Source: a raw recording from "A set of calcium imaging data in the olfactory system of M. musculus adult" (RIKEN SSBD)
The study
In vivo two-photon GCaMP imaging of the adult mouse olfactory system at several levels (sensory neuron cell bodies, their axon terminals in glomeruli, mitral/tufted cells), comparing activity during nasal airflow and during odors at several dilutions. Narrow strips are scanned at about 28 Hz to follow single sniff cycles.

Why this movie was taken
It is one recording of many in an odor series. A living, tracheotomized mouse expresses GCaMP3 (brighter when calcium rises) in olfactory bulb mitral/tufted cells, probably dendrites in glomeruli (inferred). Artificial sniffing, one cycle per 0.6 s (inferred). Odor: acetophenone 1:100 (inferred from label), 12 s; stimulus times are not recorded, and onset near 55 s is estimated from sampled trials of the series, so offset would be near 67 s. Both panels show the same 509 x 24 µm strip, 0.66 µm per pixel, enlarged 3x. Top: fluorescence, gray. Bottom: dF/F against the 48-53 s mean, blurred: black no change, red +30%, yellow +80%, white +150% or more, blue -25%, cyan -50%. 264 frames, 0.106 s apart, each averaging 3 scans; 48.0-75.9 s of an 81 s recording. No motion or bleaching correction.

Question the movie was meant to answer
Does mitral/tufted calcium change around the odor period, and if so where, in which direction, and with what timing relative to the sniff cycle?

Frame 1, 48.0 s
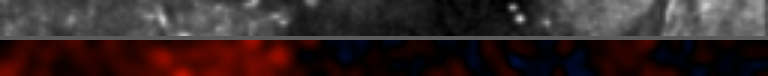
The strip crosses the surface of a living mouse olfactory bulb, where mitral and tufted cells probably spread their apical dendritic tufts inside glomeruli. In each glomerulus, the axons of sensory neurons sharing one odorant receptor release glutamate onto these tufts, while periglomerular and other interneurons restrain both the axons and the dendrites. Calcium enters the tufts during excitation and brightens GCaMP3, so inhibition can appear only as a fall from ongoing activity. Sensory neurons also follow rhythmic airflow without odor, at least partly through mechanosensation (PMC7378796), so artificial sniffing alone, about one cycle per 0.6 s, can drive the bulb rhythmically. The experiment will ask how acetophenone, expected near 55 s, changes that drive.

No odor is expected yet, but the bulb is not uniformly at rest. Two bright, textured stretches of labelled neuropil flank a dim gap that probably holds little labelled dendrite. One stretch sits roughly 5-20% above its own 48-53 s mean, most strongly toward the gap, while the other stays near its mean. The active side is probably at a high point of airflow-driven or spontaneous activity. Tissue movement seems less likely to explain so regional a rise, but one frame cannot separate these or show the sniff phase.

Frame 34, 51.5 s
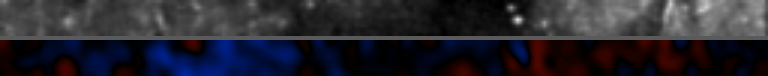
Airflow alone already drives some mitral/tufted dendrites, before any odor is expected. In the initially active stretch GCaMP3 rises and falls by about 5-10% roughly every 0.6 s, cresting near 48.6, 49.2, 49.8, 50.4 and 51.0 s. Receptor axons probably release a little glutamate with each artificial sniff. The rhythm is strongest at the end of this stretch farthest from the gap and in the neuropil beside the gap, weaker between them and just beyond the gap, and almost absent in the dim gap and at the far end of the strip. Glomeruli therefore probably differ in how much airflow-sensitive input they receive.

The high state at 48.0 s is gone within 0.3-0.4 s, so it was probably one crest on a slower fluctuation. By 51.5 s the neuropil beside the gap lies about 7-8% below its mean. That need not be active inhibition, because the reference mean includes the earlier high state.

The bright puncta shift by about 1 µm between 51.0 and 51.5 s, so tissue movement may add to the last dip. Their position shows no 0.6 s rhythm, so movement does not explain the sniff-spaced swings.

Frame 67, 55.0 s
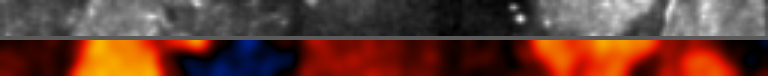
Mitral/tufted dendrites in several separate compartments are suddenly excited, most likely by the first odor-laden sniff. Through 54.8 s the small airflow rhythm continues on the initially active side. At 54.9 s one sharply bounded domain, roughly 50 µm wide, and the domain just beyond the gap both jump by about 25%; by 55.0 s they stand about 60% and 50% above their means, and a second domain beyond the gap reaches about 30-45%. The bright puncta stay within 0.5 µm of their usual place, so movement cannot explain this. A rise within 0.2 s, at the estimated onset, fits acetophenone opening strong glutamate release from receptor axons; the preceding sniffs gave nothing comparable.

A small patch bordering the bounded domain on its gap side rises 20-50% as well, while the neuropil around it stays slightly below its mean. The sharp borders suggest individual glomeruli, each driven by its own receptor type, so the initially active side contains at least three units. The one nearest the gap is not excited now; it may lack acetophenone input or be restrained by interneurons. The gap's 10-20% rise is small in absolute light and may be out-of-focus signal.

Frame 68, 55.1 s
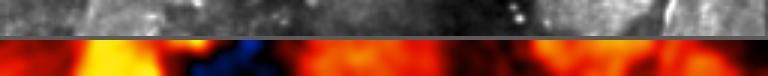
Excitation now reaches more mitral/tufted dendrites, and the glomeruli do not rise in step. Within a single 0.1 s frame, the dim neuropil on the near side of the gap climbs from about 15% to 30-50% above its mean, over a stretch roughly 90 µm wide, about the size of one glomerulus. The sharply bounded domain rises from about 60% to 80%, and the patch beside it from about 30% to 50%. The two domains beyond the gap barely change, and the far end of the strip is still near its mean.

I suggested the gap's signal might be out of focus, but its own later rise, clear far edge and brighter raw fluorescence favour a separate responding unit; only the darkest strip beside the puncta remains near its mean. Its delay of about 0.1 s probably reflects slower or weaker receptor input, since the latency of glutamate signals on mitral/tufted dendrites varies among glomeruli in other recordings (PMC8059884), although local inhibition could also hold it back. The puncta stay in place, arguing against sideways movement. The unexcited neuropil between the responders remains slightly below its mean.

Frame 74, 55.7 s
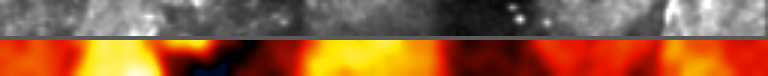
The glomeruli now follow the sniff at different phases, which suggests each receptor input has its own timing. In the dim near-side unit, mitral/tufted calcium peaks near 50-55% above its mean at 55.2 s, sags to about 40% by 55.4-55.5 s, then climbs to about 75% at 55.7 s. This second rise, about 0.6 s after the first, fits a second odor-laden sniff adding to calcium left from the first. That makes weak input a poorer explanation for its earlier delay. The patch beside the sharply bounded domain makes the same swing, about 50 to 30 to 65%, so it belongs with the early responders.

Neuropil at the far end of the strip runs about 0.2 s late: it rises from near its mean to about 45% by 55.4 s, then falls to about 30%. Slower receptor axons or delayed release from interneuron inhibition could produce that lag. The sharply bounded domain builds past 100% with little dip, while the domain just beyond the gap declines from about 50% to 35%.

The unexcited neuropil dips to about 10% below its mean at 55.4 s, then rises to about 8% above it at 55.7 s. That swing is hardly larger than its airflow rhythm before odor, so the odor has added no clear excitation there; interneurons or scattered light from its neighbours may distort it. The puncta stay put.

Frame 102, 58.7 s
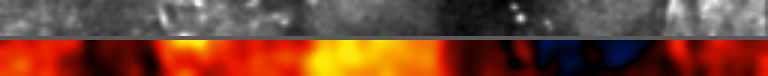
The odor response reorganises sniff by sniff as glomeruli diverge, probably while acetophenone is still flowing. The sharply bounded domain fades in steps: its mitral/tufted calcium crests near 107% at 55.7 s, then about 94, 71, 44 and 24% on the next four sniffs, and is near 8% at 58.7 s. Its neighbouring unexcited neuropil does the reverse, with crests near its mean until 56.5 s, then about 17, 29 and 35% by 58.2 s. It is therefore delayed rather than unresponsive, and scattered light from the fading neighbour cannot explain its rise.

Inhibition from active glomeruli followed by release would fit this exchange. So would the receptor input itself, since in other recordings glutamate signals adapt in some glomeruli and grow over repeated inhalations in others (PMC8059884).

Beyond the gap, the domain nearest it falls back to slightly below its mean by 58 s. A bright strip at the next border behaves differently: it climbs to about 65% by 56.0 s, holds with almost no sniff ripple until 57.1 s, and decays to 20% by 58.5 s, so its dendrites probably receive more tonic drive. The dim near-side unit keeps its sniff rhythm at about 50-80%, so the odor did not simply leave. The puncta drift by less than 1 µm.

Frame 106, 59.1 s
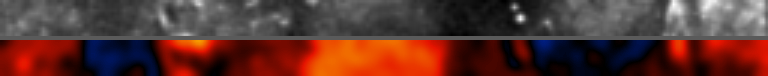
Mitral/tufted dendrites in several glomeruli lose calcium nearly together, most likely on the falling side of one sniff while odor still flows. The late-responding neuropil brightens to about 38% at 58.8 s, then drops to 10-15% above its mean by 59.1 s, and the dim near-side unit falls from about 72% to 43%. The near end falls with them. The far end instead peaks near 36% at 58.9 s before declining, consistent with its earlier lag.

These falls take about 0.3 s, quick enough to be a pause in glutamate release between inhalations, with dendrites clearing calcium. A return within the next sniff is needed to separate that from adaptation.

The sharply bounded domain passes below its pre-odor mean for the first time since onset, to about 5% below it. Its early excitation has therefore given way to the start of a net suppression, either by interneurons or through loss of ongoing airflow-driven input. The domain beyond the gap stays slightly below its mean with little modulation, and the puncta hold position, so a uniform focus shift is unlikely.

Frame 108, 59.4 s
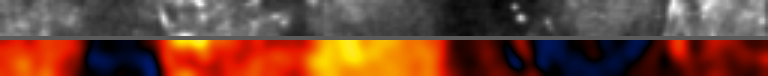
The next sniff re-excites the mitral/tufted dendrites, so the preceding fall was most likely a pause between inhalations, not adaptation. Within about 0.2-0.3 s, GCaMP3 in the late-responding neuropil climbs from about 12% to 25-40% above its mean, and the dim near-side unit rises from about 43% to 65%. Both return close to their 58.8 s level about 0.6 s later, one sniff cycle, so glutamate release from their receptor axons is probably renewed with each odor-laden inhalation. The near end of the strip and the patch beside the sharply bounded domain rise with them.

The far end instead slips from about 20% to 13%, as expected if it trails the others by a fraction of a sniff. The sharply bounded domain stays about 3% below its mean while its neighbours recover, so its loss of response is not just a low sniff phase. Sustained inhibition, receptor adaptation or axonal block remain possible. The domain beyond the gap also stays slightly below its mean, and the puncta do not move sideways, making a shared tissue shift unlikely.

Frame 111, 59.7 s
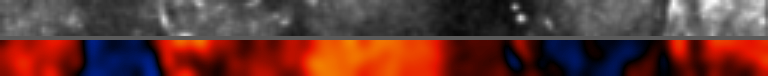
The glomeruli pass through the second half of the sniff in sequence. Mitral/tufted calcium in the dim near-side unit holds near 65% above its mean until 59.5 s, then falls to about 44% by 59.7 s, and the late-responding neuropil drops from about 36% to 15%. The far end meanwhile jumps from 13% to 26% within one 0.1 s frame, peaks near 32% at 59.6 s and starts to fall.

That peak comes about 0.6 s after the far end's last one, one sniff cycle, so this glomerulus is probably driven by each inhalation but trails the others by 0.1-0.2 s. Slower receptor axons or interneuron inhibition that delays firing could both cause it.

The sharply bounded domain sinks to about 8% below its mean as its neighbours fall. This is partly a slow downward trend and may also include less light scattered from them. The domain beyond the gap barely changes.

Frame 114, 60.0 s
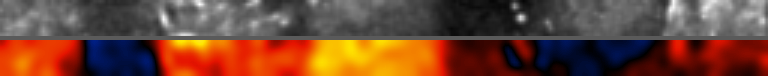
The next inhalation re-excites the mitral/tufted dendrites, so the bulb is now locked to the sniff cycle while the odor probably still flows. GCaMP3 in the dim near-side unit climbs from about 43% to 63% above its mean, and the late-responding neuropil from 15% to 37%. Most of the rise comes after 59.8 s, about 0.6 s after the previous one, as expected if receptor axons release a fresh pulse of glutamate on each sniff. The near end rises too.

The patch between the late-responding neuropil and the sharply bounded domain rises a frame earlier and reaches about 65%, with parts near 80%. It answered the odor from the first sniff, when the neuropil around it did not, so its dendrites probably belong to a different unit with stronger or earlier drive.

The far end falls from about 25% to 14% as the others rise, consistent with its lag. The sharply bounded domain stays about 7% below its mean, changing by only 1-2% while its neighbours swing by 20%, so sustained suppression or lost input is likely and its tiny ripple may be scattered light. The domain beyond the gap stays slightly below its mean, and the puncta hold position.

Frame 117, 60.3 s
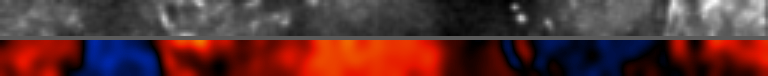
The mitral/tufted dendrites pass through another pause between inhalations, and the glomeruli relax to different depths. Calcium in the late-responding neuropil falls from about 37% above its mean to 14%, with some parts near 7%, while the dim near-side unit declines from about 63% to 37%. The near end falls from about 40% to 20%. The dim unit keeps the largest sustained component under its sniff rhythm, probably through longer glutamate release or slower calcium clearance.

The far end does the reverse, stepping from 14% to about 25% by 60.1 s before easing to about 20%. That step comes about 0.6 s after its last one, supporting a delayed response to each sniff.

The sharply bounded domain deepens from about 7% to 12% below its mean. Its slow decline continues, and scattered light lost from its fading neighbours may add to it. The domain beyond the gap stays about 5% below its mean, and the puncta hold position.

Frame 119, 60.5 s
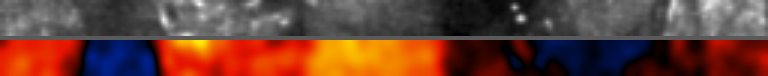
Another inhalation re-excites the mitral/tufted dendrites about 0.6 s after the last, so odor-driven glutamate release probably still recurs on each sniff. GCaMP3 climbs in the late-responding neuropil from about 14% to 34% above its mean, and in the dim near-side unit from 37% to 57%; the near end also rises.

The patch beside the sharply bounded domain leads again, reaching about 57% by 60.4 s, while the surrounding neuropil makes most of its rise in the next 0.1 s. This repeat makes noise an unlikely cause. The patch may be a separate small glomerulus or hold dendrites with earlier or stronger input. Tufted cells are one candidate, since mitral and tufted cells lock to the sniff differently in other recordings (PMC7378796), but nothing here identifies the cell type.

The far end lags as before, dropping from about 21% to 15%. The sharply bounded domain stays about 10% below its mean despite its brightening neighbours, so scattered light explains little of its signal and sustained suppression or lost input remains likelier.

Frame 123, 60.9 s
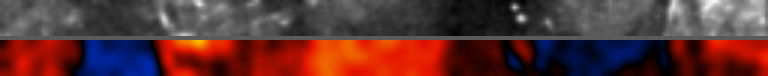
The mitral/tufted dendrites complete another sniff in staggered order, so the glomeruli keep their own timing within a shared rhythm. Calcium in the dim near-side unit peaks near 60% above its mean at 60.6 s, then sinks to about 38% by 60.9 s. The late-responding neuropil falls from about 38% to 17%, as glutamate release probably pauses between inhalations.

The far end jumps from 15% to 28% in one frame at 60.6 s, holds near 30% until 60.8 s, then eases. This step comes one sniff after its last, and the fast rise fits a delayed burst of input better than slow calcium build-up.

The patch beside the sharply bounded domain falls to about 38% by 60.8 s, then rebounds to about 47% while its surroundings stay low. It is probably leading the next sniff, as it led the last ones. The suppressed domain deepens slightly, to about 12% below its mean.

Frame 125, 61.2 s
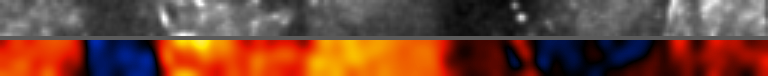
The next inhalation re-excites the mitral/tufted dendrites, about 0.6 s after the previous rise, and the patch beside the sharply bounded domain leads again. That patch had already rebounded by 60.9 s; its surroundings follow, climbing from about 17% above their mean to 40% by 61.2 s, while the patch reaches about 70%, with parts near 90%. Earlier or stronger receptor input to those dendrites, or a separate small glomerulus, is therefore likelier than noise.

Calcium in the dim near-side unit rises from about 38% to 56%. Its crests have fallen from about 80% near 57 s to just over 60% and are now levelling off, so its receptor input or dendritic response has probably adapted partly. The late-responding neuropil's crests are instead still creeping upward.

The far end again runs late, staying near 18-20%. The sharply bounded domain stays about 10% below its mean between two brightening neighbours, as expected if its suppression or loss of input is sustained. The domain beyond the gap still barely participates.

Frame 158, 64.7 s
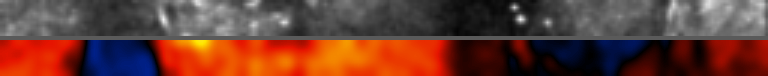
The odor state persists for about six more sniffs, but the glomeruli drift in opposite directions. In the late-responding neuropil, mitral/tufted calcium keeps building: its sniff crests rise from about 41% to 52% above its mean and its troughs from 18% to 24%. Growing glutamate release over repeated inhalations would explain this, as imaged in some glomeruli elsewhere (PMC8059884), and fading local inhibition is an alternative. The dim near-side unit eases only from crests of about 62% to 57%, and the near end holds near 45%, so their receptor input probably adapts little now. The patch beside the bounded domain slips from about 71% to 65%, so it does not share the gain of the neuropil around it.

The far end's delayed crests fall from about 32% to 25%, less than half their size near 56 s, so its input probably adapts. The sharply bounded domain stays about 10% below its mean, so its suppression or lost input lasts many sniffs.

The puncta move by up to 1 µm across the strip around 61-62 s and return, and a third one becomes clearer, so slight focus drift could bias small changes there.

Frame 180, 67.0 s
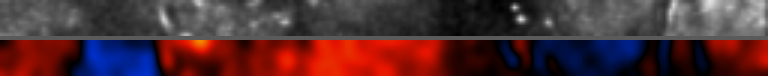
The mitral/tufted dendrites keep following the sniff through 66.6 s, so odor-driven glutamate release probably continues until close to the expected offset. GCaMP3 in the late-responding neuropil crests at 64.8, 65.4, 66.0 and 66.6 s, one sniff apart, at 52-55% above its mean, its strongest response of the odor period. The dim near-side unit crests with it at about 55-57%.

The far end still lags, cresting near 25% at 65.0, 65.6, 66.2 and 66.8 s, when the others are falling. These crests are far below its early ones of about 60%, which supports adaptation of its input, although its rhythm is intact.

By 67.0 s, the late-responding neuropil falls to about 16%, the near end to 15% and the dim unit to 28%. All are below their recent troughs of about 25%, 25% and 35%, so this could be the odor ending or an unusually deep pause between inhalations; only a missing next rise would decide. The sharply bounded domain deepens to about 15% below its mean, showing no release from suppression yet.

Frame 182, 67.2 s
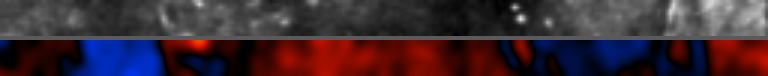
The odor-driven excitation is probably ending. The late-responding neuropil peaked at 66.6 s, so its mitral/tufted dendrites should have been peaking again near 67.2 s; instead they keep losing calcium. GCaMP3 there falls from about 16% above its mean to 5%, the dim near-side unit from 28% to 16%, and the near end from 15% to 3%. A missed rise in several glomeruli at the estimated offset fits receptor axons no longer releasing odor-driven glutamate, with the remaining signal reflecting calcium clearance and slow indicator decay. One delayed sniff could still mimic this.

The patch beside the sharply bounded domain also drops, from about 33% to 21%, without its usual early rebound. The far end declines to about 15% after a small rise at 67.1 s. The sharply bounded domain sinks a little further, to about 17% below its mean, so its suppression or lost input outlasts this first decline; less light scattered from its fading neighbours may account for the step.

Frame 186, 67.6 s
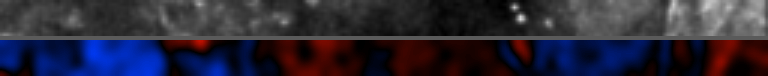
The odor response keeps decaying. The mitral/tufted dendrites have now gone about 1.0 s since their 66.6 s peak without a new rise, so the odor-driven drive has most likely ended, and a merely delayed sniff is a weaker explanation. GCaMP3 in the dim near-side unit sinks from about 16% above its mean to 4%, mostly by 67.4 s and more slowly afterward. That decelerating fall fits calcium clearance and indicator decay after receptor axons stop releasing odor-driven glutamate, although a halt in airflow would look similar.

The near end slips to about 7% below its mean, while the late-responding neuropil settles near or slightly below its mean. Post-odor inhibition or tired receptor axons could explain the near end's undershoot. The patch beside the sharply bounded domain settles near 10% without a clear rebound.

The sharply bounded domain stays about 18% below its mean, so its suppression or lost input persists after neighbouring excitation has faded. The far end falls from about 15% to 5% with no lagged peak.

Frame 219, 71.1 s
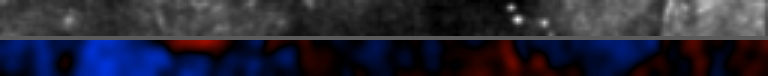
The bulb has settled into a post-odor state: excitation is largely gone, suppression is not, and airflow still reaches the dendrites. The dim near-side unit loses its last few percent of GCaMP3 signal by about 68.5 s and then hovers at its mean. The patch beside the sharply bounded domain keeps crests of about 15% near 68.2, 68.7, 69.3, 69.9 and 70.5 s, roughly one sniff apart. Its mitral/tufted dendrites are therefore probably still driven by each airflow cycle, so the excitation elsewhere ended because odor left, not because airflow stopped.

The near end undershoots to about 10% below its mean by 68.5 s and climbs back to about 5% below by 71 s, fitting a fading inhibition or receptor fatigue. The sharply bounded domain stays 16-18% below its mean, now at least 4 s after the estimated offset, with no trace of the airflow rhythm it shared before odor. Loss of airflow-driven glutamate input explains that readily; long-lasting inhibition remains possible.

The puncta, displaced by just over 1 µm since about 60 s, return together to their pre-odor position by 70.5 s and then slip about 1 µm the other way. Small changes near them and at the far end are probably partly movement, but the broad suppression predates this shift.

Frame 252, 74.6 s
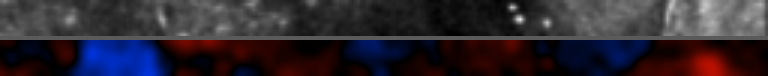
Airflow-driven activity regrows in some glomeruli while the sharply bounded domain stays silent. The near end's mitral/tufted dendrites recover gradually, from about 5% below their mean to 3% above it averaged over a sniff, and their sniff crests grow from near zero at 71.4 s to about 10% at 73.8 and 74.4 s. Receptor axons there are probably again releasing glutamate with each sniff as inhibition or fatigue wanes. The late-responding neuropil recovers more weakly, from about 3% below to 3% above its mean.

The patch beside the bounded domain still ripples every 0.6 s, but it now crests about 0.2 s after the surrounding neuropil, whereas it led during odor. A far-end patch shows a similar late ripple, growing to crests of 15-20% by 74.1-74.6 s. The puncta move far too little at this rhythm to cause these swings, though the shift near 70.5 s may have brought the far-end dendrites into focus.

The bounded domain remains about 16% below its mean with no sniff rhythm, over 7 s after the estimated offset. Its sharp border with recovering neighbours favours a glomerulus-specific loss of input, or inhibition, over a shared focus change.

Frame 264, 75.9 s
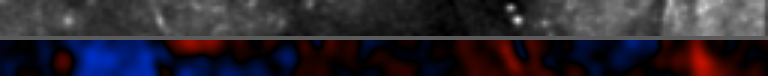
Airflow alone still drives some mitral/tufted dendrites well after the odor response has ended. The near end crests at 75.1 and 75.7 s at about 10% above its mean and falls to slightly below it between, and the late-responding neuropil follows with crests of about 3% and 10%. This 0.6 s spacing matches the sniff, so receptor axons probably release small pulses of glutamate with each airflow, perhaps through mechanosensation (PMC7378796) or residual odor. The swings resemble those before odor and are far smaller than during it, which suggests that odor ended while airflow continued.

The patch beside the bounded domain and the far-end patch also keep the rhythm but crest later, near 75.2-75.3 and 75.8-75.9 s, when the near end is falling. Airflow therefore reaches these dendrites at different effective phases, through slower receptor axons or delaying inhibition.

The sharply bounded domain between two rhythmic regions stays about 15% below its mean and flat, over 8 s after estimated offset. A shared focus shift is therefore unlikely; lost airflow drive, receptor fatigue and persistent inhibition remain possible. The dim near-side unit stays near its mean. The puncta slip by about 1 µm at the end.

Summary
In each glomerulus, sensory axons sharing one odorant receptor excite mitral/tufted dendrites, while interneurons restrain both. Calcium entry brightens GCaMP3. Before odor, dendrites on one side of the strip already rose and fell by 5-10% every 0.6 s, probably driven by airflow. From 54.9 s several sharply bounded domains were excited, probably by the first odor-laden sniff. One bounded domain peaked near 107% at 55.7 s, faded sniff by sniff over about 3 s, and passed below its mean by 59.0 s. Its neighbour stayed unexcited until about 57 s, then grew with each sniff to crests above 50% by 65-66 s. Other glomeruli brightened and dimmed every 0.6 s throughout, probably with each pulse of receptor-axon glutamate, while the far end lagged and weakened. The last odor crest came at 66.6 s, the next was missing, and excitation decayed by about 68.5 s. Small airflow-spaced swings continued afterward and grew by 73.8 s, but the bounded domain stayed about 15-18% low to the end.

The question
The movie answers largely. Mitral/tufted calcium clearly changes around the estimated odor period, and the change differs by glomerulus. The dim near-side unit is excited throughout, with crests easing from about 80 to 55%; the bounded domain goes from excitation to suppression; its neighbour is recruited late; and the domain just beyond the gap responds only briefly before ending slightly below its mean. During odor the far end trails the late-responding neuropil by about 0.17 s, and a patch beside the bounded domain leads it by about 0.05 s. Three other trials of the same odor show the same lag and largely the same pattern. Absolute sniff phase remains unknown because airflow was not recorded. Onset and offset are inferred, and without another odor or a no-odor trial, odor specificity is not tested. Position drifts by 1-1.5 µm and limits small, slow changes, but it does not follow the sniff.

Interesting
First, the bounded domain's suppression outlasts the estimated offset by over 8 s, and it also loses the airflow rhythm it showed before odor. This points to lost or fatigued receptor input, and in other work suppressed mitral/tufted calcium usually accompanies reduced glutamate (PMC8059884), but inhibition or axonal block could also explain it. Bleaching is unlikely, because the domain is bright again at the start of each trial. I am sure of the low signal, unsure of the cause. Imaging receptor axons and dendrites together, with and without local GABA-receptor blockers, would separate these.

Second, timing depends on both glomerulus and odor. The patch that leads slightly during odor crests about 0.2 s after its surroundings when only air is flowing afterward, and the far end is late throughout odor. I am fairly sure of these lags; slow receptor input or delaying inhibition could cause them. Recording airflow while varying sniff rate and concentration, and comparing axon with dendrite latency, would test it.

Third, the bounded domain fades while its neighbour is recruited sniff by sniff. Release from lateral inhibition would fit, but so would independent adaptation and growth of their receptor inputs; I am unsure which. Silencing the early domain's receptor axons alone would decide.

